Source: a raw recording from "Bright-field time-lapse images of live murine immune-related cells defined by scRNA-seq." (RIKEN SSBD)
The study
The depositors filmed single live mouse cells, then isolated each with an automated cell picker and assigned its type by single-cell RNA sequencing. One set covers three cell lines (T cell, leukemia, hematopoietic progenitor), apparently imaged as a mixture (inferred from the file name); another covers primary blood CD4+ T, CD8+ T and B cells.

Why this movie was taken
It is one recording of many in a collection pairing bright-field movies with sequencing-defined cell types, and was not chosen for any event. This cell was assigned to the hematopoietic progenitor line. No treatment, stimulus or control is recorded; medium, temperature and substrate are unknown. Transmitted light, Nikon Ti2-E, 20x objective, one focal plane; grey level is optical contrast that depends on focus, not a reporter. 30 frames, 1 min apart, 0 to 29 min. Field 32 x 32 µm, enlarged 4x to 0.08 µm per pixel, so fine detail is interpolated; contrast is fixed and no frames were dropped or averaged. The crop appears re-centred on the cell (inferred), so travel across the dish cannot be read. No structures are labelled.

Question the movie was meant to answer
What do the outline, size and internal texture of one live cell of this type look like over 29 min, and do they change?

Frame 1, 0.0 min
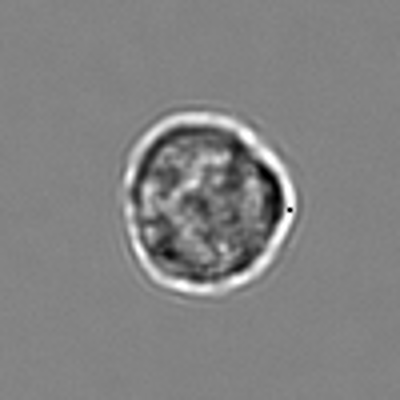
The cell is a living mouse hematopoietic progenitor from a cultured line, filmed alone before sequencing identified it. Progenitors of this kind typically grow in suspension, with a large nucleus, a thin shell of cytoplasm packed with mitochondria, ribosomes and vesicles, and an actomyosin cortex under the membrane. Cortical tension pulls such a cell toward a sphere, while local actin assembly, or local weakening of the cortex that lets internal pressure push the membrane out, makes bulges. The movie asks how stable that balance and the internal arrangement are over half an hour without any recorded stimulus.

At the start the cell is rounded and about 13–14 µm across, large enough for a growing, cycling progenitor. Its margin is sharp and unbroken, and the interior is richly textured, which fits an intact cell, though nothing here tests viability directly. The cell is not perfectly round: one flank swells into a broad, low bulge, set off by a shallow indentation and underlain by a smooth, dark crescent lacking the granularity of the interior. This is probably organelle-poor cytoplasm in a bleb or blunt protrusion; a single frame cannot distinguish them. No nuclear boundary can be assigned confidently, and no condensed chromosomes or cleavage furrow are evident, so mitosis is not indicated.

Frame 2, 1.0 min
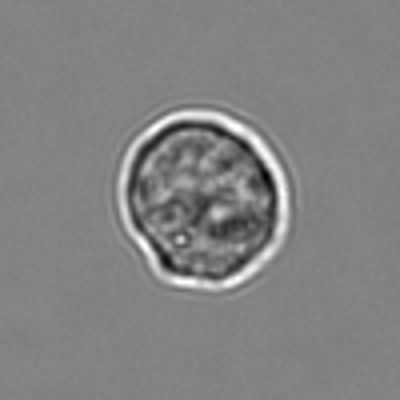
The cell is remodelling its surface within a minute: the first bulge has sunk back into the outline and its dark crescent has thinned to a narrow rim, while a low, blunt swelling bounded by a shallow indentation now shows about a third of the way around. Loss of a bulge this quickly fits bleb retraction, in which actin and myosin reassemble under the detached membrane and pull it in, but a small actin-driven protrusion could also withdraw this fast. Overall diameter is about the same, so the cell changes shape without obvious swelling or shrinkage.

The interior is also rearranged, with a compact bright granule, probably a vesicle or lipid droplet, now distinct near the new indentation. Organelle movement may contribute, but the whole pattern changed, so rolling of the cell or a focus shift is likely too. A simple in-plane turn fits poorly, because the indentation now lies on the opposite side of its bulge; tumbling out of plane remains possible.

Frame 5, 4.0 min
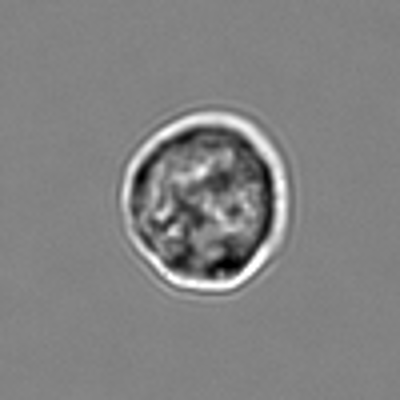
The progenitor keeps remodelling its surface, but the activity stays at one pole instead of appearing at random sites. There the cell pushes out a broad, shouldered cap by 2 min, draws it into an off-centre corner by 3 min, and by 4 min has relaxed to a blunt, flattened end with the earlier indentation gone. The opposite side stays smoothly curved and overall size barely changes. Cortical tension or actin assembly is probably uneven around the cell, with a weaker or more active cortex at this pole. The cap is granular, so organelle-bearing cytoplasm fills it, unlike the clear crescent at the start; this fits a blunt protrusion or a mature, refilled bleb.

The bright granule remains near this pole through 3 min, shifting by a micron or two, which argues against large-scale tumbling over that period. By 4 min it is no longer distinct, and stronger patches of contrast lie at the pole; organelles may have regrouped, but a focus change or slight roll could produce the same pattern.

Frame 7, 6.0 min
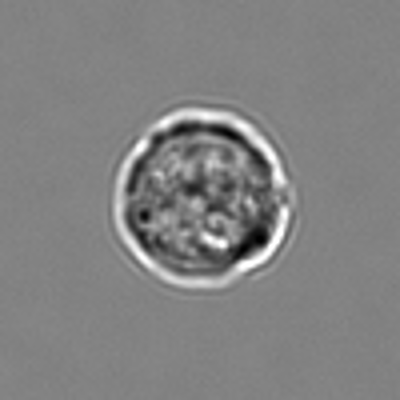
The progenitor is now deforming at several places, so the earlier idea of one persistently active pole no longer holds. By 5 min the blunt pole has rounded up, while the opposite end has become a shouldered cap and one flank has flattened, with small granules close beneath its faint margin. A minute later those angles have softened and a new bulge stands out elsewhere, with a sharp notch on one side. Either the weak or active cortical region shifts around the cell, or the cell rolls and shows a different face; the reshuffled interior makes rolling hard to exclude.

The new bulge holds a smooth, dark wedge that the granular interior does not enter, much like the first bulge. That fits a young bleb, with fluid cytoplasm entering ahead of organelles, though an actin-rich protrusion could also exclude them. The margin is interrupted near this bulge, but the cell keeps its size and texture, so a surface fold or out-of-focus bulge is likelier than rupture.

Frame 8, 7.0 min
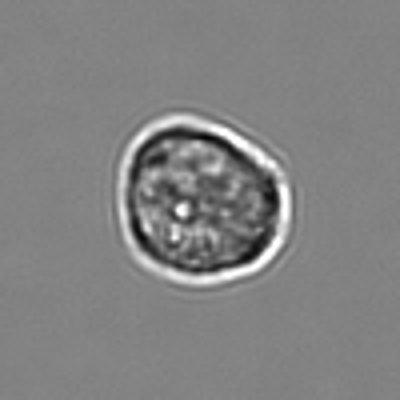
The progenitor has absorbed its latest bulge and become an asymmetric, egg-like cell. The notch is gone, and the dark wedge has given way to a thin, patchy rim, with granular cytoplasm now reaching close to the margin. This fits a bleb that was pulled back or refilled as cortex reassembled beneath its membrane, though a withdrawn actin protrusion would look similar. The same side still ends in a blunt corner, and the flank beside it has straightened, probably because cortical tension is uneven there; a roll could also reveal a flatter face.

The margin is continuous again, which strengthens the case against rupture. The cell's outline is slightly smaller, but a shape change in depth could explain that without volume loss.

Inside, the bright bar and dark spot have disappeared and a compact bright granule has appeared near the middle. It is probably a vesicle or lipid droplet brought into focus by organelle movement or rolling, but it cannot be matched to the earlier granule.

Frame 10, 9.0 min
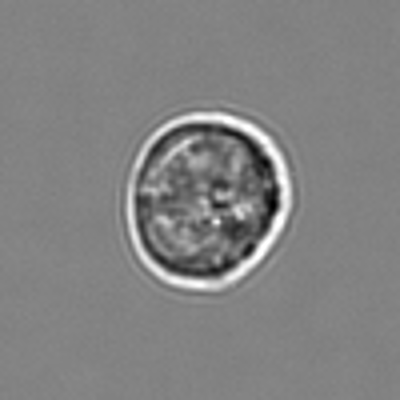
The progenitor's cortex rounds up most of the cell while leaving one side angular. By 8 min the long straight flank has bowed outward and the blunt corner has become a small point with a dark spot beneath it. By 9 min that point has softened, and the margin beside it has straightened, ending in a new shallow corner. Local cortical contraction or uneven tension probably drives this, though rolling could bring different contours into view. Overall size holds, so the slight reduction at 7 min was not the start of progressive shrinkage.

On the opposite side, a smooth bright arc about 4 µm long now lies just inside the margin, setting off a thin, clear crescent from the granular interior. It may be part of the nuclear edge or the base of a shallow bleb, but a surface fold is also possible. A ring-like body about 2 µm across appears at 8 min, perhaps a vacuole, but cannot be followed reliably to 9 min, so organelle motion and focus change remain inseparable.

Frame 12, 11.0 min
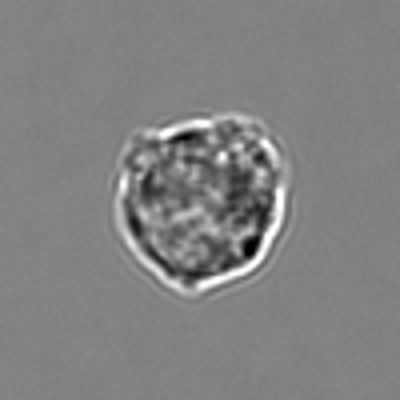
The progenitor shifts from smooth rounding to deformation at several sites, giving its most irregular outline so far. By 10 min it is boxy, with shallow dents on both flanks. A minute later two bulges, roughly 3 and 5 µm wide, stand at neighbouring shoulders with a taut-looking margin between them, while the opposite end narrows to a blunt point. Contraction in some cortical stretches probably lets weaker ones yield, though actin assembly could drive the bulges instead.

Both bulges hold granules, so organelle-bearing cytoplasm has entered them, unlike the clear early bulges. Their margins are faint, probably because they bulge above or below the focal plane. Apoptotic cells also bleb, but overall size holds and no fragments or obvious condensation appear, so death is not indicated.

The inner arc is gone by 10 min, when another curved line partly encloses a smoother central area. That could be the nuclear edge, but it too is lost by 11 min, so rolling or focus change leaves it unresolved.

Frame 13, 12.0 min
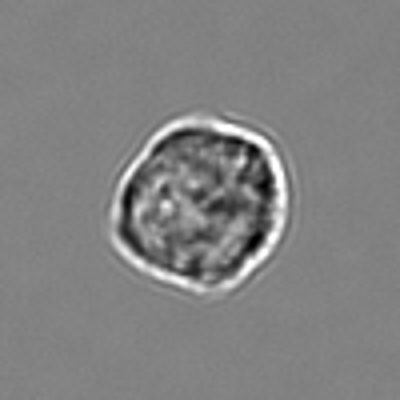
The progenitor takes back both bulges within a minute, and its cortex again encloses the whole cell. Where the two granular shoulders stood, the margin is now sharp and continuous, with a dark rim beneath much of it. Actin and myosin probably reassembled under the bulged membrane and pulled it in, pushing organelles back toward the cell body; withdrawal of actin-driven protrusions, or a roll that hid the bulges, would look similar. Complete recovery at a steady size, about 12.5–14 µm across, further weakens the case for death or rupture.

Tension still looks uneven: the cell is a rounded polygon, with a new corner on one flank, a shallow dent above it and the earlier point now broader.

A compact dark body stays beside the opposite flank, slightly elongated and close to another shallow dent. If it is one structure, that argues against a large roll, but the rest of the interior is rearranged and the bright granule cannot be matched, so organelle movement, a modest roll and focus change all remain possible.

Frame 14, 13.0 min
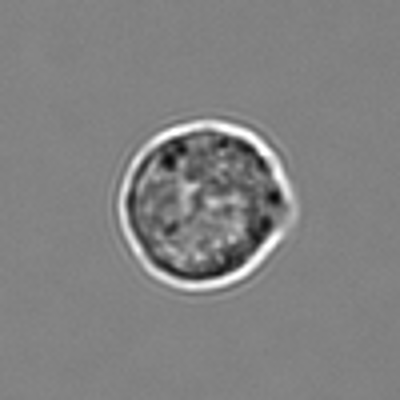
The progenitor rounds up over most of its surface and confines its deformation to one small cone. The corner and dent seen a minute ago are smoothed away, and the margin around the far side is now an even arc, as expected if cortical tension has become more uniform there. On the other side, two nearly straight stretches of margin converge on a tip, much like the small point at 8 min. Blebs usually have domed fronts, so this tented shape better fits local actin assembly or membrane pulled by a small attachment, though neither can be seen. The margin fades at the tip, probably because it leaves the focal plane; diameter holds near 14 µm, so leakage is unlikely.

Two compact dark bodies flank the cone's base, and another pair lies near the margin across the cell. They may be vesicles or dense granules. The dark body followed earlier may be one of them, but the bright granule is gone, so rolling or refocusing could account for much of this rearrangement.

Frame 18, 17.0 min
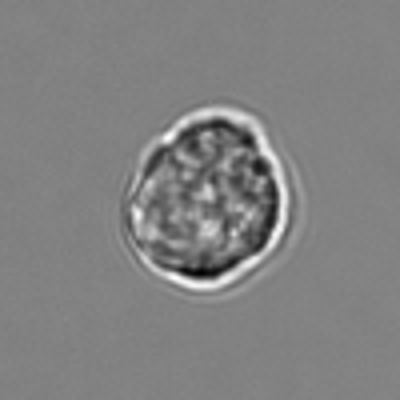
The progenitor moves from small local deformations to reshaping its whole body. By 14 min the cone is replaced by a blunt shoulder with a dark body tucked in its corner, so any attachment holding the tip was brief. The shoulder broadens into a bulge by 15 min and is absorbed into a rounded-triangular outline by 16 min. Two bright granules, probably vesicles or lipid droplets, stay 2–3 µm apart on the opposite side from 15 to 16 min. Their persistence argues against a large roll, so the cortex itself probably drove that change.

By 17 min the cell has narrowed across its former long axis and lengthened roughly at right angles to it, raising a broad granular cap between two indentations. Contraction around the cap's base could push cytoplasm into it, but the granule pair is lost, so rolling may contribute. Beside the cap, a clear, dark crescent under a faint margin resembles the early blebs. The cell stays about 12–15 µm across, without fragments or a complete cleavage furrow.

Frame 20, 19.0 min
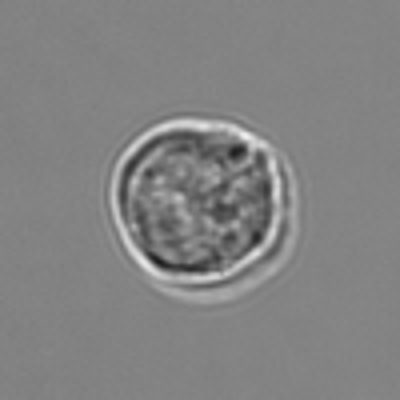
The progenitor takes back the broad cap and rounds up, so the narrowing at its base was a reversible contraction or a viewing effect rather than the start of division. At 18 min the cap still stands, now skewed, packed with granules and edged by a faint, ragged margin, probably because it bulges out of the focal plane. By 19 min the main outline is continuous and nearly round, about 13 µm across. Cortical actomyosin probably regained tension and drove cytoplasm back into the body, although a roll could hide the cap.

A dark body stays near the cap's former shoulder throughout; if it is one structure, it argues against a large roll. Beside it a short bright line runs inward, perhaps a membrane fold left by retraction.

The pale band outside one flank, and the inner arc and clear crescent across the cell at 19 min, are probably not blebs. They lie a similar distance, just under 2 µm, from the main margin and in the same direction, while the empty medium becomes smoother on that side of the field. This fits two exposures of the moving cell overlaid, perhaps where neighbouring camera tiles were blended, and the overlay also weakens the margin.

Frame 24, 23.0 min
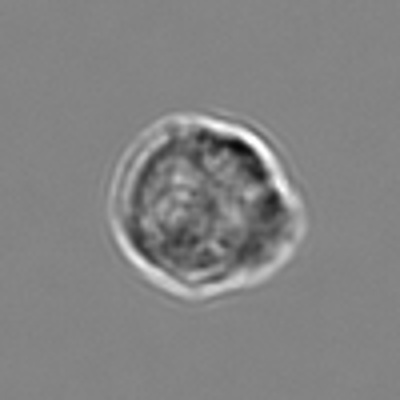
The progenitor passes from a compact to an irregular outline, but the strength of this deformation is uncertain because the frames probably overlay two exposures of the moving cell. At 20 min its cortex encloses a boxy body about 12–13.5 µm across with one small shoulder. A minute later the body looks diamond-shaped, with dark granules lining a faint, uneven margin. By 22 min several shallow scallops and a broad granular bulge ring part of the surface. By 23 min the scallops have mostly smoothed, while a bulge filled with dark, granular cytoplasm remains below a notch. Patchy cortical contraction probably displaces cytoplasm into weaker stretches, though actin assembly could also push them out, and some scallops and part of the bulge may be the edge of the second view.

Paired contours about 1–1.5 µm apart follow one flank at 21 min and the opposite flank at 23 min. They fit a displaced second view better than a thin bulge or a clear, shallow bleb. The combined outline, about 15 by 13–14 µm, therefore does not show swelling, and the weaker margin and interior contrast are not signs of a failing cell. No fragmentation or division furrow appears.

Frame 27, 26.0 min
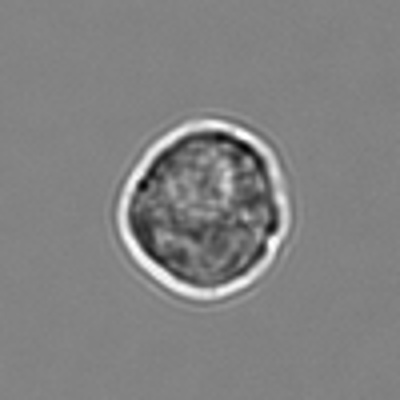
The progenitor regains a compact body within a minute and then shows only small surface dents. By 24 min the dark, granular bulge is gone. Actomyosin may have pulled the surface in and returned organelles to the body, but a roll could hide the bulge, and part of it may have come from a second exposure overlaid on the first. The inner arc now lying along that flank is matched by a pale arc outside the opposite margin, so it is probably the shifted edge of such a second view, not membrane bounding granule-poor cytoplasm. At 25 min the flank carries a shallow dent; by 26 min a small notch with a dark spot beside it lies farther round the same side, perhaps a fold gathering surplus membrane.

The outline is about 12.5–14 µm across, close to its size earlier in the movie, so there was no lasting swelling. By 26 min the overlay has nearly cleared and the margin is sharp and continuous, which argues against rupture.

At 24–25 min granules crowd away from a smoother zone along the opposite side, possibly the nucleus pressed off-centre. Its loss by 26 min, amid a rearranged interior, leaves organelle movement, rolling, focus change and the fading overlay unresolved.

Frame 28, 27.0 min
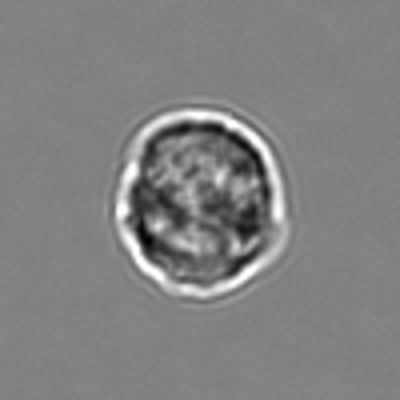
The progenitor starts deforming again, mildly and on two sides at once. Where the small notch sat at 26 min, it now pushes out a low corner about 2–3 µm wide with a faint margin and little granularity, while a larger dark patch lies just inside. A weakly supported stretch of membrane probably yielded beside the fold, letting organelle-poor fluid enter first as in a young bleb, though an actin-rich protrusion could look the same. If the notch was a fold of surplus membrane, it could have supplied some of the new surface.

The opposite flank, smooth a minute ago, is now shallowly scalloped, with a dark wedge beneath it, which suggests patchy cortical contraction. The cell is at most slightly larger in outline, 13–14 µm across, consistent with reshaping rather than swelling.

Dark clumps and bright granules stand out more strongly across the interior, but only to about the strength of the first minutes, as the overlay of two exposures ends. Organelles may also have clustered, or focus may have changed or the cell rolled slightly, so condensation from cell death is not indicated.

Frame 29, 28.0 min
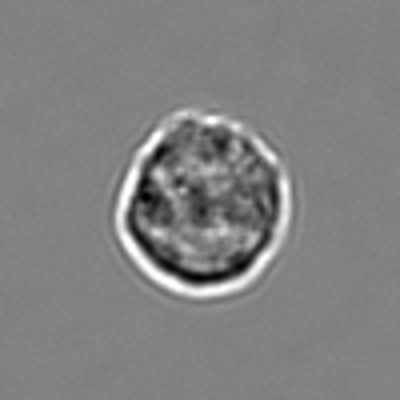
The progenitor swaps its deforming and smooth sides within a minute. The low corner and scalloped flank have been absorbed into an even arc with a continuous dark rim, as expected if actomyosin regained tension beneath the yielding membrane. The opposite end, smooth a minute ago, now narrows between two nearly straight flanks into a blunt cap with a small bulge and a faint, beaded margin. Contraction elsewhere probably pushed cytoplasm toward a weaker stretch of cortex there, though local actin assembly could also shape it. Granules reach almost to the cap's edge, so it is not a clear, young bleb like the corner at 27 min.

A simple in-plane turn fits poorly, since two separated deformations became one broad one, but an out-of-plane roll could exchange the two faces, and the interior is again rearranged. The strong interior contrast of 27 min persists almost unchanged and is no higher than in the first minutes, so it gives no sign of progressive condensation. The cell spans about 12.5–14.5 µm, as a minute ago, so this is reshaping without clear swelling.

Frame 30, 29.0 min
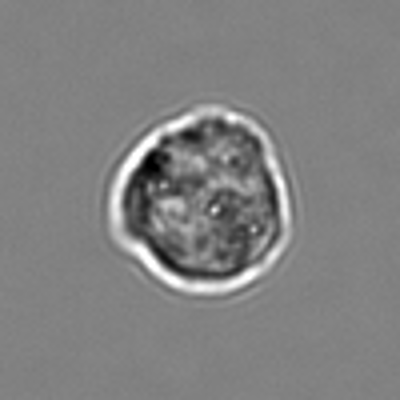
The progenitor ends the recording still remodelling: it partly rounds up its blunt cap while a new bulge swells on a neighbouring flank. The cap's beaded margin is now more continuous, suggesting that cortex has regained support there. The new bulge ends in a clear indentation and holds a smooth, granule-poor band about 1–2 µm deep, as in the first frame. This fits a shallow bleb filling with fluid cytoplasm, though actin assembly could also exclude organelles. Across the cell, another inner arc bounds a thin crescent by a low corner, perhaps a second bleb or a fold.

Two compact bright granules, probably vesicles or lipid droplets, have come into view, and a dark clump lies at the bulge's shoulder; organelle movement, rolling or refocusing could explain them.

The cell spans about 13.5–14 µm, against 13–14 µm at the start. Over 29 min its outline and visible texture changed repeatedly while its size stayed broadly stable, with no visible division or fragmentation; the cause of the activity remains unknown.

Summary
A rounded hematopoietic progenitor keeps its shape by balancing cortical actomyosin tension against internal pressure. Where cortex weakens, membrane can bleb outward; local actin assembly can also push it out. This cell repeatedly deformed and recovered. The clear bulge at 0 min was absorbed by 1 min, and other bulges and corners came and went through 6–7 min. Two granular shoulders at 11 min disappeared by 12 min, followed by a small cone at 13 min. A broad cap rose at 17–18 min and was gone by 19 min. The outline then looked irregular at 21–23 min and compact again by 24 min, but frames from about 17 to 26 min, most strongly at 19–25 min, probably overlay two exposures of the moving cell, so double contours, faint margins and apparent widening there are not reliable biology. Clear deformation resumed at 27–29 min. Reassembly of cortex probably drove many recoveries, but actin and myosin were not labelled. Granules and inner contours changed throughout; organelle movement, rolling and focus changes could not be separated. No division, fragmentation or lasting rupture was seen.

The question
The movie answers partly. The outline is clearly changeable: rounded with one bulge at 0 min, egg-like at 7 min, two-shouldered at 11 min, nearly round with a cone at 13 min, capped at 17 min and irregular again at 29 min. Size is broadly stable, about 12–14.5 µm across in singly exposed frames; the roughly 15 µm outline at 21–23 min includes the second view and does not show swelling. One focal plane cannot give volume. Texture is granular, with bright granules, dark clumps and sometimes clear crescents, and it changes between frames. Those internal changes are answered poorly, because rolling, refocusing and the overlay could produce them and no nucleus could be assigned confidently. Two of three other recordings of this line compared here stayed rounded and changed outline from minute to minute by a similar amount; the third was elongated with a thin tail. This activity is therefore not unique to this cell, but four cells cannot show what is typical.

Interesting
1. Bulges sometimes disappear within a minute (0–1, 11–12 and 18–19 min, the last under a partial overlay). This could mean fast bleb retraction: blebs in other cells expand for about 10–30 s and retract over 1–2 min [PMC4632591], so frames a minute apart can miss a whole expansion. I am confident of the shape changes but only moderately of blebbing. Image membrane, F-actin and myosin every second; compare myosin inhibition with Arp2/3 inhibition.

2. Clear crescents lie beneath the margin in singly exposed frames, with inner arcs at 9 and 29 min. They could be young blebs, with the arc marking old cortex left behind, or organelle-poor cortex, folds or refraction at a thick edge. Similar arcs at 19, 23 and 24 min are better explained by the overlay. Confidence in any one explanation is low. Three-dimensional imaging of membrane, F-actin and mitochondria would distinguish them.

3. One side of the view deforms at 0, 6–8 and 13 min, although other sides also deform, notably at 1–4, 11, 17–18 and 28–29 min. This could reflect weak polarity or intermittent attachment, or chance. Confidence is low, as rolling could change the face seen. Map curvature in many cells carrying a fiducial label, on adhesive and non-adhesive surfaces, with a centrosome marker.

